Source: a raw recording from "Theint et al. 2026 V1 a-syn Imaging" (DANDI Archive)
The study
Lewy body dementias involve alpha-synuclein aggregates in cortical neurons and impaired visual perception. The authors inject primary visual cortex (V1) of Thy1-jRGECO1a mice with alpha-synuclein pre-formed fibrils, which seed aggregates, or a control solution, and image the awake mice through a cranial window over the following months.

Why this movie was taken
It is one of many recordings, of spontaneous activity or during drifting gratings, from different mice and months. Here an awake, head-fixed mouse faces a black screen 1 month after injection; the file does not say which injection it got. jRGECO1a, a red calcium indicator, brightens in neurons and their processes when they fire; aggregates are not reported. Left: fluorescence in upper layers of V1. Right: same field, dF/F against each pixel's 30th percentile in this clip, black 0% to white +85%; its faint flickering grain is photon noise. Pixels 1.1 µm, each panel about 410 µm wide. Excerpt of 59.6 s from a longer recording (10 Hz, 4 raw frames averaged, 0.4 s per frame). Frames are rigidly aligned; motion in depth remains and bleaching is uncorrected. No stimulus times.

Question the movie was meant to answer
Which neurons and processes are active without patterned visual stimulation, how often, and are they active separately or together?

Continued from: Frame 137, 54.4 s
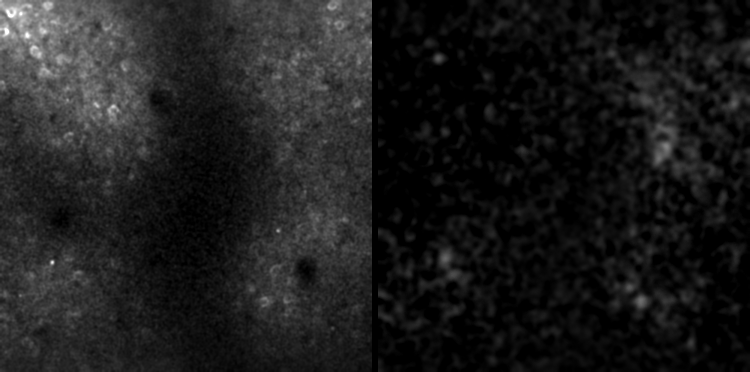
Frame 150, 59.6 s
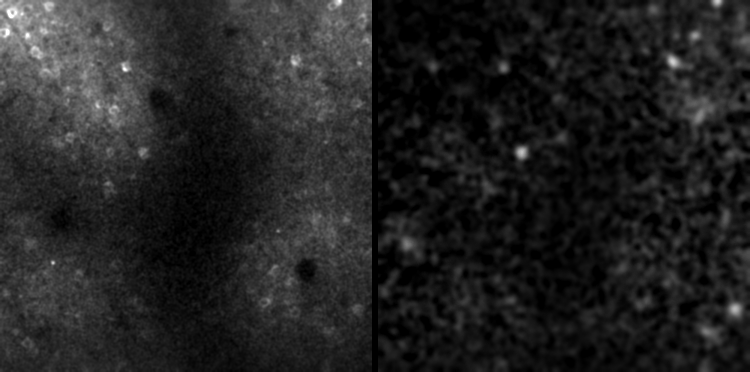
The network is recruited into two broad events separated by solitary firing, falls into a brief trough, and ends in a new shared rise. By 55.2 s the patch across the vessel has given way to neuropil raised on both sides, with two somata active between the corner cluster and the vessel shadow and several more across the vessel. By 56.0 s most have quieted. At 56.8 s one soma beside the shadow fires alone against low neuropil, probably through private input. At 57.2 s neuropil rises on both sides and the lower-edge cell of 32.8 s fires with a neighbour. By 57.6 s the rise reaches about 16% in the far upper corner across the vessel, where somata fire strongly.

At 58.0 s signal drops 5 to 9% below baseline everywhere, the shadow included, probably a shared pause after this event. By 59.6 s neuropil is up again, by 8 to 12% across the vessel but only 2 to 6% on the other side, and the soma beside the shadow is active, so one cell can fire both alone and within a shared event. Cells toward the far corner and lower edge across the vessel join it, with another diffuse patch 50 to 60 µm from the earlier one, probably different local processes.

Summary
In this awake mouse, layer 2/3 pyramidal neurons (probable depth) of V1 stayed active facing a black screen. Recurrent circuits, long-range inputs and arousal probably raised excitation briefly in many dendrites and axons, while usually only a few somata reached strong firing. Each burst admits calcium, which jRGECO1a reports until it is cleared. The indicator is fast in such mice (half-decay 0.11 to 0.18 s under anaesthesia, PMC6181368), so most transients filled one or two 0.4 s frames and longer ones imply continued spiking.

Activity alternated between scattered firing, with neuropil near or below baseline (1.6, 22.0, 32.8 s), and shared rises in neuropil and changing groups of somata (4.0, 12.0, 24.0, 32.0, 42.0, 45.2, 57.6 s). The largest came at 18.8 s, with neuropil up 13 to 19% and about 30 somata active. Some rises were regional (22.8, 35.2, 50.4 s). Membership changed but overlapped: one soma beside the diving vessel fired at 9.6, 12.4 and 47.6 s.

Troughs at 20.4, 26.4, 43.2 and 58.0 s reached every region by similar fractions, the vessel shadow included. Lost light or large depth shifts are unlikely main causes: bright, steady puncta did not follow these swings, and ring sharpness changed by only a few percent. There was no lasting trend from start to end.

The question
Scattered somata on both sides of the vessel and diffuse neuropil are active, with only a few resolved processes (3.6, 45.2 s). They act both separately (10.4, 47.6, 56.8 s) and together (4.0, 18.8, 45.2 s), with staggered onsets within groups. Clear neuropil peaks come about every 2.3 s on average, 0.8 to 4.8 s apart. A median of 5 somata were active per frame, but counts varied far more than when each cell's record was shifted independently in time, and rose with neuropil (correlation 0.76), so joint firing exceeds chance. Spots that ever fired strongly did so a median of 3 times in the minute; silent cells are not counted, so this is no population rate. Small depth movements could still alter single cells. The injection is unknown, so nothing here bears on alpha-synuclein.

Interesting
First, neuropil is mostly shared across the field, yet its balance shifts between patches within about 0.4 s (22.8, 48.0, 52.0 s), with no regular alternation. In other work on mouse V1, neuropil was coherent over at least 200 µm (PMC5519560). Separate inputs may add to a common drive. I am fairly sure of both parts and unsure of their cause; recording pupil, running and thalamic or callosal axons would test it.

Second, one soma beside the vessel shadow fires alone at 56.8 s and with others at 0.0, 46.0, 49.6 and 59.6 s. It may be driven by both private and shared input. Its recurrence is clear, its coupling uncertain; longer multi-plane imaging could measure how closely it follows the population.

Third, corner-cluster cells are bright at rest, yet some still show transients (2.8, 46.0, 52.8 s). High expression, raised resting calcium or calcium-insensitive indicator stored in lysosomes, as reported for jRGECO1a (PMC4846379), could explain this. The brightness is certain, its cause is not. A calcium-insensitive co-label or lifetime imaging with a suitable calcium sensor would help.

